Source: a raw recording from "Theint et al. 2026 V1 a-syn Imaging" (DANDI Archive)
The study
Lewy body dementias involve alpha-synuclein aggregates in cortical neurons and impaired visual perception. Thy1-jRGECO1a mice were injected in primary visual cortex (V1) with alpha-synuclein pre-formed fibrils, which seed aggregates, or a control solution, and imaged awake through a cranial window over the following months.

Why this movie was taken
It is one of many recordings across mice and months, of spontaneous or visually evoked activity; it was not chosen for what it shows. The mouse is awake and head-fixed, 1 month after injection; which injection it got is not stated. Left: fluorescence of jRGECO1a (shown in grey), a calcium indicator that brightens when neurons and their processes fire; it does not report aggregates. Right: same field, rise above each pixel's own 30th percentile in this clip (dF/F, black 0% to white +79%); faint flickering grain is photon noise. Upper layers of V1, 1.1 µm per pixel. By protocol, gratings drifting in one of 8 directions were shown for 1 s, with 3 s of gray screen between; onset times and directions are not in the file. Excerpt of 59.6 s, 150 frames, 0.4 s apart, each averaging 4 raw frames, so fast events are blurred. Frames are aligned sideways; motion in depth remains.

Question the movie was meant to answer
Which cells in this field change in fluorescence while the mouse views gratings, when, and how strongly?

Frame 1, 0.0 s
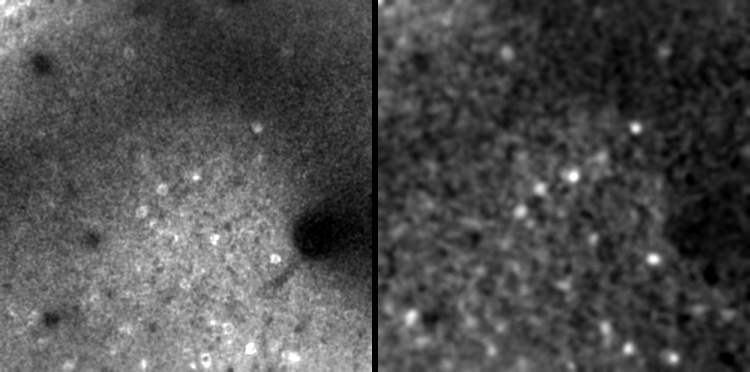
The excitatory neurons of upper-layer V1 carry jRGECO1a here, since Thy1 drives expression mainly in pyramidal cells. Several somata appear as rings because the indicator fills cytoplasm and is largely kept out of the nucleus, while the hazy glow between them is neuropil, the mesh of dendrites and axons. The large dark gap with a branch running from it, and the smaller dark spots, are probably blood vessels, which hold no indicator and shadow the tissue below.

When a neuron spikes, voltage-gated channels admit calcium, which binds the indicator and raises its fluorescence; in Thy1-jRGECO1a lines the signal then halves within about 0.1 to 0.2 s (measured under anaesthesia, PMC6181368), so a rise lasting longer implies continued firing. In mouse V1, many such cells are tuned to drifting direction, so each grating should recruit a different sparse subset. The recording asks which cells are recruited, and how strongly; whether this cortex was seeded with alpha-synuclein fibrils is unknown.

The network is already active: about ten somata stand well above their own baselines, including a loose row of three in the central field, one above them, one beside the large vessel and several along the lower edge. Neuropil is raised too, by about 18% across the field. One frame cannot say whether a grating or ongoing activity in the awake animal drove them, and a field-wide rise could also come from the tissue's position in depth.

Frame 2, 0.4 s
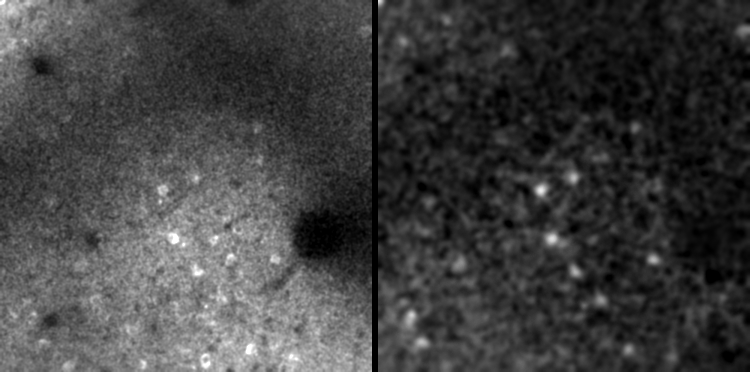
The active set turns over within 0.4 s. The middle soma of the central row holds its rise, its right neighbour fades by part, and the left one loses more than half. The cell above them and the one beside the large vessel also fall, as do those along the lower edge. Meanwhile a soma just below the row, another below that, and a weaker one further down rise, the first from near baseline to about 60%, which suggests that they have just fired.

The fading cells probably stopped spiking, since calcium signals in these mice halve well within one frame; the persistent one is probably still firing. With neighbours rising and falling together, this looks like sparse, cell-by-cell recruitment rather than one synchronous response. Neuropil dF/F also drops across the field, from about 18% to 11%, so shared input may be waning. However, thin dark vessel-like lines newly visible in the tissue suggest that the brain also shifted slightly in depth. No grating can be inferred yet.

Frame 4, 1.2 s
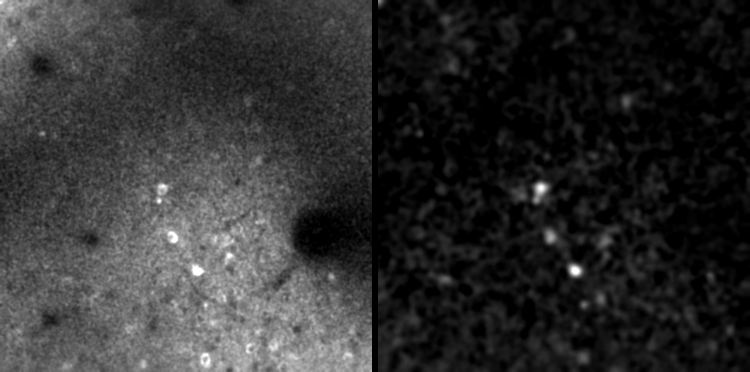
Activity narrows to three nearby pyramidal cells that peak at different times. The middle soma of the earlier row stays raised throughout, so it probably keeps firing. The soma below it climbs to a strong peak at 0.8 s, then loses about half its rise by 1.2 s, as expected if a short burst ended and calcium is being cleared. The next one down holds a modest rise until 0.8 s, then jumps to become the brightest, which suggests a fresh burst. A small spot touching the middle soma also brightens late; it may be its dendrite or another cell's process.

The right neighbour, the cell beside the large vessel and the lower-edge cells reach or approach baseline, while neuropil dF/F drops further, so shared drive is probably waning. Opposite changes in adjacent somata favour separate spiking over a uniform loss of focus. But the decaying soma now shows a clearer ring and other somata fade from the raw view, so a depth shift may contribute. No grating onset is evident.

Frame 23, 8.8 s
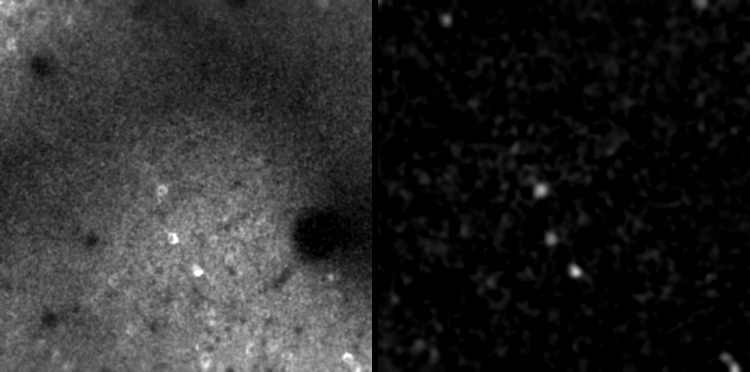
The cortex alternates between broad and sparse activity. At 1.6 s the whole field darkens, and a soma just below the large vessel is the only strong cell. By 2.0 s neuropil is raised by about 8% and the trio's first two cells flare again, to some 74% and 62%, so their pause was brief. As they fade, about a dozen other somata are raised at 2.4 s, many between the trio and the large vessel or along the lower edge. Most of this has gone by 3.6 s. Neuropil rises again at 6.4 s with a partly different set of cells, halves by 7.2 s, rebounds at 8.0 s and is gone at 8.4 s. The spacing of just over 4 s matches the grating cycle, so shared visual drive is plausible, but two rises cannot establish it. A depth shift probably contributes at 2.4 s, because dF/F also rises along the vessel branch as its shadow weakens.

At 8.8 s the same three pyramidal cells rise together, more weakly than their earlier peaks, while neuropil is low. They may share input, or return to focus together; the second cell's rise at 6.4 s with much weaker signals in the others argues for some independent firing. The small spot outshines the middle soma at 4.8 s but is absent at 8.8 s, so it is probably another cell's process rather than that soma's dendrite.

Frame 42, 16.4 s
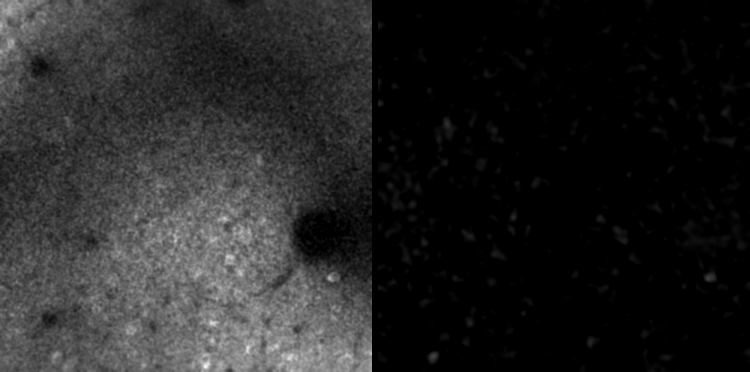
The recruited pyramidal set keeps changing while neuropil gives little sign of shared drive. As the trio's 8.8 s activity fades, neuropil stays close to baseline at 10.0 s apart from a faint upper-central patch, then lifts by only about 3% around 12 s. Strong signals come from single cells instead: a soma between the trio and the large vessel reaches about 78% at 9.6 s, and one near the lower edge about 75% at 10.8 s.

The soma just below the large vessel is raised from 9.6 to 11.2 s, dims by 12.8 s and is strong again at 13.6 to 14.4 s. It was also bright at 1.6 and 6.0 s. At 1.6, 6.0 and 13.6 s the rest of the field was at its darkest, so this cell probably comes into focus as the tissue moves, rather than following a shared drive.

The trio does not act as a unit: its first cell is raised at 11.2 and 12.8 s, while the third peaks near 55% at 13.2 s and is still raised at 14.0 s. Separate firing is therefore likelier than a shared return to focus.

Neuropil jumps to about 6% in single frames at 14.8 and 16.0 s. By 16.4 s nearly every soma and the neuropil are near baseline. The vessel branch is sharper, so a depth shift probably adds to this quiet. Depth or tilt may also explain the low signal along the lower edge at 10.0 s.

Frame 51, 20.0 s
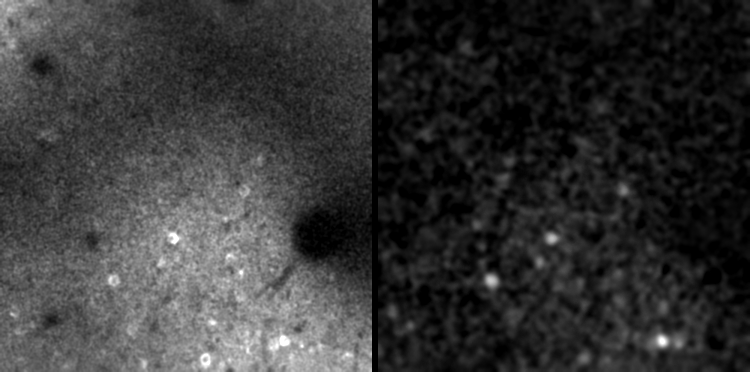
The cortex leaves its lull through a broad neuropil rise, then recruits pyramidal cells in turn. Only a few somata brighten at 16.8 s; neuropil climbs by 17.6 s and is raised by about 6% almost everywhere at 18.4 s, where a 4 s rhythm running from the rises at 2.0 and 6.4 s predicts, which fits grating-driven input. Strong somatic signals follow: one central cell and one toward the lower edge rise by 18.8 s, and the central cell strengthens slightly at 19.2 s as the other weakens. A thin streak above them, bright at 18.8 s and mostly gone by 19.2 s, is probably a dendrite.

Neuropil then falls to baseline at 19.6 s and is back near 6% at 20.0 s. By that time the central cell has faded, while different somata dominate: two in the left-central field and one near the lower edge below the large vessel. The upper of the two is the second cell of the opening trio, so that neuron is firing again. The one-frame dip is brief for a change in shared drive, and the vessel branch, blurred around 19 s, has sharpened again, so a depth shift probably exaggerates this turnover.

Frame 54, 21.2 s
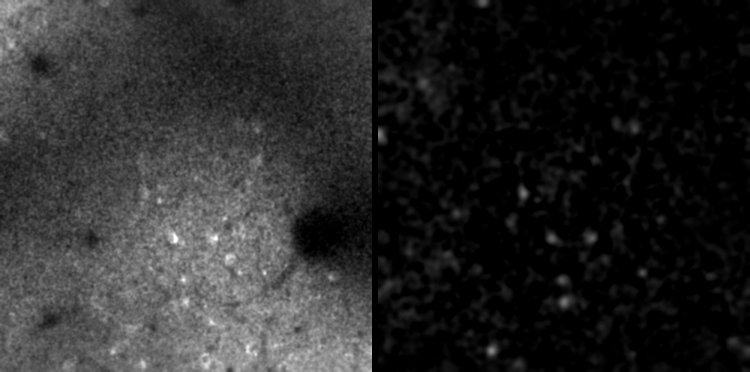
The cortex passes through a brief run of individual pyramidal responses before shared activity collapses. The upper of the two left-central somata strengthens to a sharp peak at 20.4 s, probably from a fresh burst, then declines. By 20.8 s its right-hand neighbour has flared from near baseline, along with one soma above them, the first cell of the opening trio, and a close pair of spots below. A ringed soma just below that neighbour stays in view with little rise, which favours real firing over a local change of focus.

By 21.2 s neuropil has dropped from about 8% to baseline across the field and the active cells keep only weak signals. This trough fits the interval before the next expected drive near 22 s. Calcium clears fast enough in these mice for the somata to fade this quickly once they stop firing. But thin processes appear as other somata fade, and the whole field dims together, implying that a depth shift adds to the fall.

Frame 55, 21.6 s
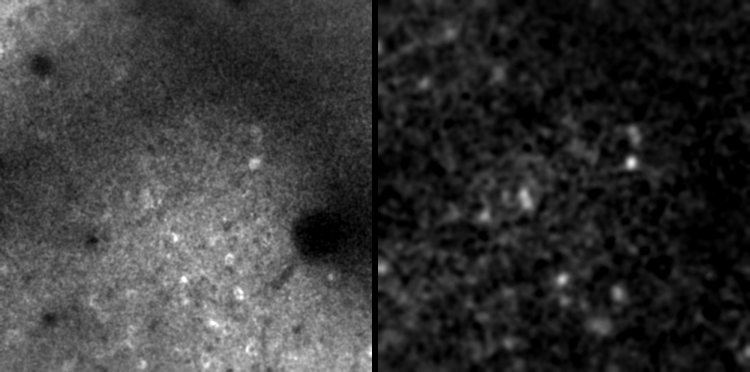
V1 swaps its active pyramidal set within 0.4 s as neuropil lifts off its trough. The two left-central neighbours that dominated at 20.4 to 20.8 s lose their remaining rise. Meanwhile a soma above the large vessel flares from near baseline to become the strongest cell, and a ringed soma below and to the left of the vessel rises too. In the close pair below the fading neighbours, the upper spot strengthens while the lower one fades. Opposite changes so close together favour separate firing.

The modest, field-wide neuropil rise comes 4 s after the one that began at 17.6 s, so it may be the start of the next grating-driven input. However, the thin processes seen at 21.2 s have vanished and the right-hand neighbour is almost gone from the raw view, so the focal plane probably moved again. This supports the earlier suspicion that the trough was partly a depth shift, and leaves the new somata's rises provisional.

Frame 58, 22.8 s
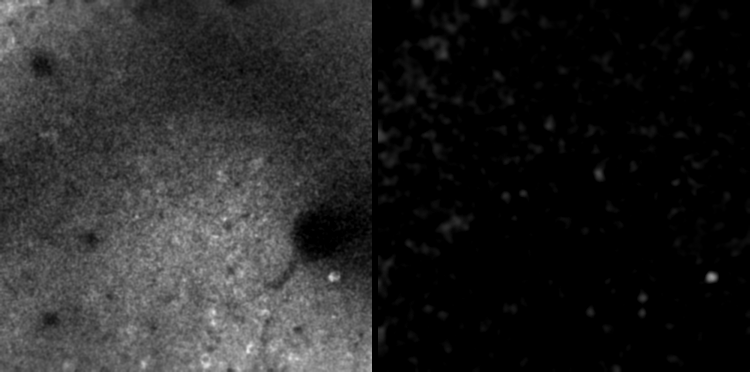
V1's shared lift proves short, and a few pyramidal cells peak in turn before nearly all signal is lost. Neuropil, about 6% at 21.6 s, halves by 22.0 s. The soma above the large vessel stays strong to 22.0 s, then fades over the next two frames, so its firing probably tapered rather than stopping at once. By 22.0 s the upper spot of the close pair has largely faded. At 22.4 s a soma near the tip of the vessel branch flares from a weak signal to become the brightest, probably a short burst.

By 22.8 s that flare is almost gone and neuropil is at or below baseline except faintly toward the upper left. The somata could clear their calcium this quickly, but with the vessel branch darker and somata missing from the raw view, a depth shift or tilt probably contributes. The soma below the large vessel brightens meanwhile, as it did in earlier dark frames, so it has probably come into focus.

The 21.6 s lift matched the 18.4 s rise in size and began 4 s after neuropil started climbing at 17.6 s, so it keeps the 4 s rhythm. It lasted only about 1 s, and activity already under way at 20.0 to 20.8 s blurs its start.

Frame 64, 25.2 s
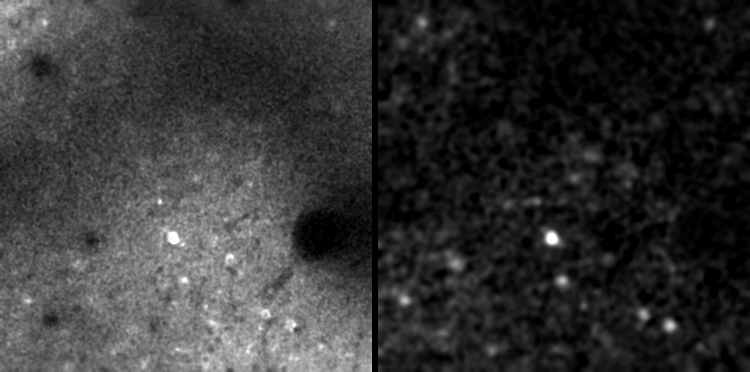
V1 stays quiet for about 2 s, with only isolated cells bright, then recruits several pyramidal neurons at once. The soma below the large vessel holds its rise until 23.6 s; since it brightens whenever the field darkens, a shift into focus is at least as likely as repeated firing. A spot near the lower edge flares at 23.2 s and decays by 24.0 s, consistent with a short burst. Neuropil stays near baseline through 23.6 s and lifts by only about 1% by 24.0 s, as expected between drives.

By 25.2 s one left-central soma, the second cell of the opening trio, has become the strongest cell. It was already in view as a ring at 24.4 and 24.8 s with almost no rise, which argues for a sudden burst rather than arrival in focus. The soma below it, two further left and a pair toward the lower right brighten too, as neuropil jumps to about 6% across the field. This comes 3.6 s after the 21.6 s lift, near the expected start of the next drive, so shared input is plausible. But the vessel branch has blurred, so refocusing may add to the weaker rises.

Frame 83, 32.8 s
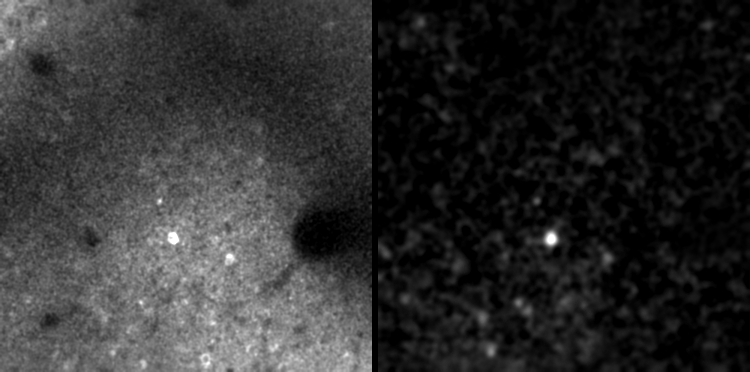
One left-central pyramidal neuron bursts repeatedly while the rest of the recruited set turns over around it. It holds its peak through 25.6 s as neuropil reaches about 8%, falls near baseline by 26.4 s, bursts again at 28.4 to 28.8 s, lingers to 29.6 s, is silent from 30.4 to 32.4 s and is the brightest cell once more at 32.8 s. Its bursts start 3.2 and 4.4 s apart, only loosely like the grating cycle. The 25.2 s burst began with a neuropil rise, but those at 28.4 and 32.8 s came as neuropil was falling, so they do not follow broad input at a fixed delay. Visual drive, ongoing activity or both could explain them.

Meanwhile neuropil falls to about 1% by 26.8 s, has a small lift near 28.0 s, and rises again from 29.6 to 32.0 s at roughly 4 to 7%, 4.4 s after the 25.2 s rise, so the field-wide rhythm continues. A lower-edge cell is active at 26.0 to 26.4 s, one near the lower-right corner to 28.0 s, one above the large vessel at 26.8 s, several left-sided somata at 30.4 s and another lower-edge cell at 31.6 s.

The repeating soma is hard to find in the raw view at 27.6 s, so depth motion may sharpen its cycle. At 30.4 s, though, it is visible as a ring with little rise, which favours real bursts.

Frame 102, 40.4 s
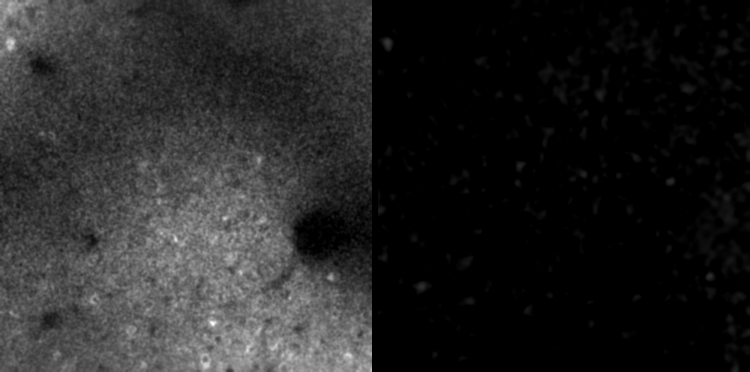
V1 shows two more field-wide rises, with the left-central neuron bursting in both. It stays strong at 33.2 s and fades by 34.0 s, when a soma up and left of the large vessel and a cluster near the lower-right edge are active. At 34.4 s neuropil reaches about 8%, and the left-central neuron returns to the top of the scale, together with the third cell of the opening trio; the neuron holds this to 34.8 s. By 35.6 s it is silent, while two somata toward the large vessel flare. Neuropil peaks again at 36.0 s and drops to baseline by 36.4 s.

After about 1.5 s of quiet, neuropil lifts at 38.0 s and stays raised by 4 to 7% until 40.0 s. The left-central neuron rises to about 60% at 38.4 s, and two other somata dominate at 39.2 s, one near the vessel-branch tip and one far left.

The broad rises begin near 29.6, 34.0 and 38.0 s, close to the grating cycle, so a stimulus-linked rhythm is now better supported. The neuron's own bursts, 1.6 s and then 3.6 to 4 s apart, are less regular, as expected if only some come from gratings. By 40.4 s nearly everything is at or below baseline. A thin dark line at 39.2 s and different cells in the raw view at 40.4 s suggest that the tissue also shifted in depth, so this silence is not clearly neuronal.

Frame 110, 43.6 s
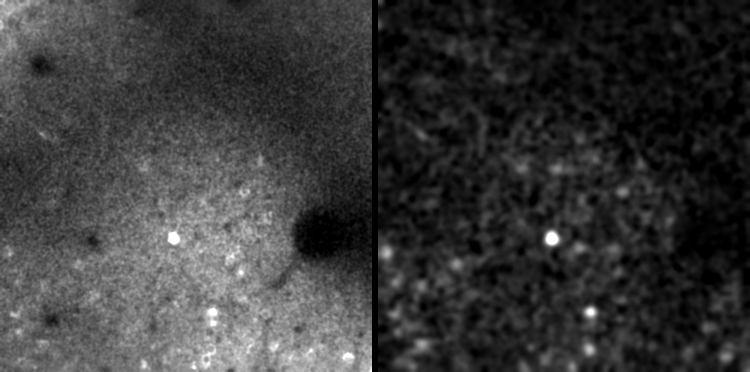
V1 leaves its silence with a broad rise in activity, and after a dip a second rise brings bursts in two pyramidal neurons. Only scattered somata lift weakly at 40.8 and 41.6 s, but by 42.0 s neuropil is raised by about 6% almost field-wide. This comes 4 s after the 38.0 s rise, which keeps the rhythm expected of grating drive without proving it; a change of focus is not excluded. A central soma, the third of the opening trio, peaks at 42.0 s and is back near baseline by 42.4 s, while one at the lower-left edge holds its rise through both.

Neuropil sinks to about 1.5% at 42.8 s, then climbs again to nearly 8% at 43.6 s. At that moment the left-central neuron jumps to the top of the scale. It was already faintly in view with little rise, as was a lower-edge soma that also flares while its touching neighbour barely changes, which favours separate bursts. Both come 1.6 s after the first rise but coincide with the second, so they may belong to a late phase of the same response, a reaction to grating offset, or ongoing activity. Thin processes newly visible suggest that a depth shift contributes too.

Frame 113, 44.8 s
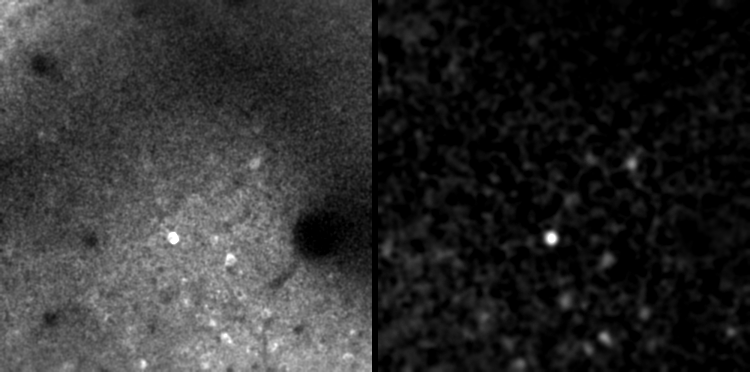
One left-central pyramidal neuron stays strongly active for 1.2 s while weaker responders turn over around it. Its rise remains at the top of the scale through 44.4 s and its bright spot is only slightly smaller at 44.8 s. Calcium signals in these mice halve in well under 0.4 s, so it almost certainly kept firing, although the display limit hides how its rate changed. It keeps this signal while other cells enter and leave the raw view, which makes focus an unlikely cause.

The lower-edge soma that flared with it lasts to 44.0 s, but is nearly gone by 44.4 s. A cell to its right flares at 44.0 s, holds at 44.4 s and fades by 44.8 s, while two somata between the bright neuron and the lower edge rise only at 44.4 s.

Neuropil stays at 7 to 8% until 44.4 s, then falls to about 2.5% field-wide. Shared drive may be ending, but the abrupt loss and sharper vessel branch suggest that a depth shift exaggerates it.

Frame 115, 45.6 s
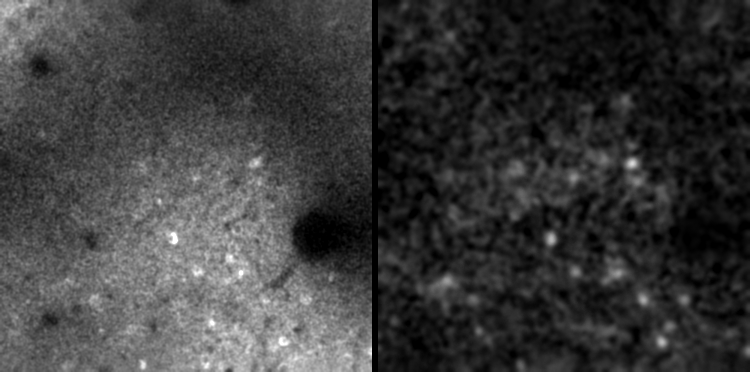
The left-central pyramidal neuron is winding down, but slowly. Its rise falls from the top of the scale at 44.8 s to about 52% at 45.2 s and 48% at 45.6 s. Calcium alone would clear faster in these mice, so it is probably still firing at a lower rate. Its soma now looks like an incomplete ring rather than a filled spot, probably because the cytoplasm is dimmer and the dark nucleus shows again, or because a slightly different plane crosses it.

Around it, nearly all other signal vanishes at 45.2 s, then neuropil rebounds by 45.6 s to nearly 9%, one of the stronger lifts so far, clearest above and around this neuron, with several somata toward the lower right and a patch at the lower left. The lift comes 3.6 s after the 42.0 s rise, near the next expected drive, so grating input is plausible. However, the soma up and left of the large vessel fades from the raw view and returns within 0.8 s along with the whole field; a brief depth shift probably exaggerates both the dip and the rebound.

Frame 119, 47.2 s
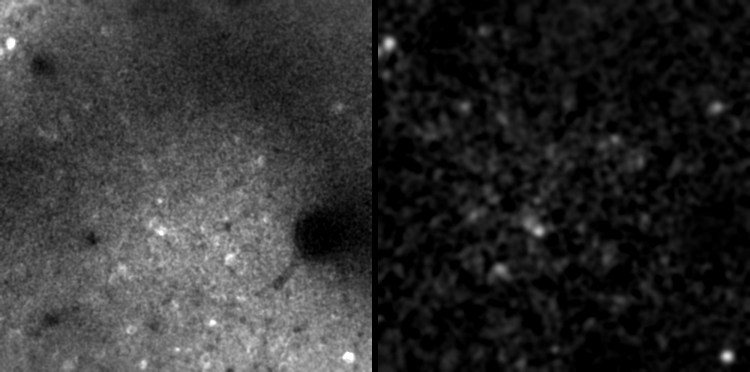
V1's shared lift peaks and passes into a chain of individual pyramidal bursts. Neuropil reaches about 9% at 46.0 s, as many somata join, especially toward the lower right, then sinks to about 4% by 46.8 s, without returning to baseline. The left-central neuron loses nearly all its rise by 46.0 s, while a soma to its right becomes the brightest, holds to 46.4 s and falls by about 40% by 46.8 s as a clear ring, so it probably fired on at a lower rate before stopping. A curved strand from it toward a lower soma shows only at 46.0 s, probably a process of either cell.

An upper-left soma peaks at 46.4 s. The lower-right corner soma flares at 46.8 s and the one at the upper-left edge at 47.2 s; both were already faint rings with little rise, which favours real bursts. Late responses to a grating near 45.6 s or ongoing activity could explain them. By 47.2 s, however, the right-hand soma gives way to a neighbour last seen at 45.6 s, so depth motion probably shaped its onset and disappearance.

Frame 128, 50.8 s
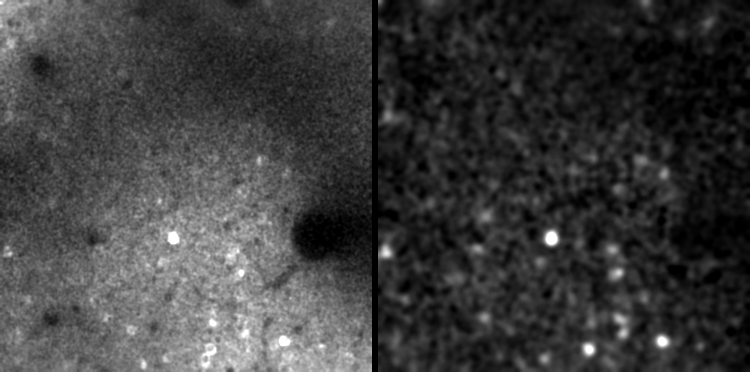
V1 falls quiet for roughly 1.5 s, then recruits several pyramidal neurons as neuropil lifts across most of the field. Neuropil first regains 5 to 7% at 47.6 to 48.0 s, when the upper-left edge soma is at the top of the scale and a lower-right cell flares; by 48.4 s that flare is gone, the edge soma has dropped to about a quarter and neuropil is at baseline. The whole field dims in this one step, so depth motion may share in it, although calcium clears quickly enough to allow it. The corner soma fires until 47.6 s, dims, and fires again alone at 49.6 s, without broad input.

Neuropil begins to rise at 50.0 s, 4.4 s after the last shared lift, which suits grating drive, and by 50.8 s reaches nearly 10%. By 50.4 s the repeating left-central neuron and two cells nearer the lower edge have flared. The neuron was already a partial ring with little rise at 48.8 and 49.6 s, so it probably burst, and it strengthens by 50.8 s. One of a touching lower-edge pair then joins while its partner barely changes, which favours separate firing. The left of the first two lower somata loses most of its rise within 0.4 s, so its burst was probably brief.

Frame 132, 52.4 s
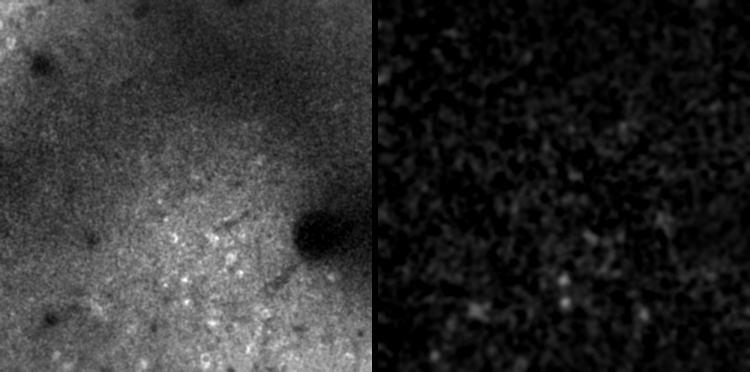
V1's shared lift persists to 52.0 s as a staggered run of pyramidal responses winds down, then weakens. Neuropil eases from nearly 10% to about 6 to 7% between 51.2 and 52.0 s and halves to about 3% at 52.4 s, so shared drive is probably waning. The left-central neuron stays high at 51.2 s, falls to about half by 51.6 s and is weak by 52.0 s, yet remains in the raw view as a partial ring, which favours a fading burst over loss of focus.

Others peak later. A soma to its left and one below the vessel-branch tip flare at 51.2 s, while one between this neuron and the branch stays strong through 51.6 s and fades by 52.4 s, probably having fired longer. The lower-right corner soma flares at 51.6 s.

By 52.4 s a thin dark line, probably a capillary, has appeared beside two newly visible spots with weak rises. A depth shift therefore probably deepens this decline and may create those weak rises.

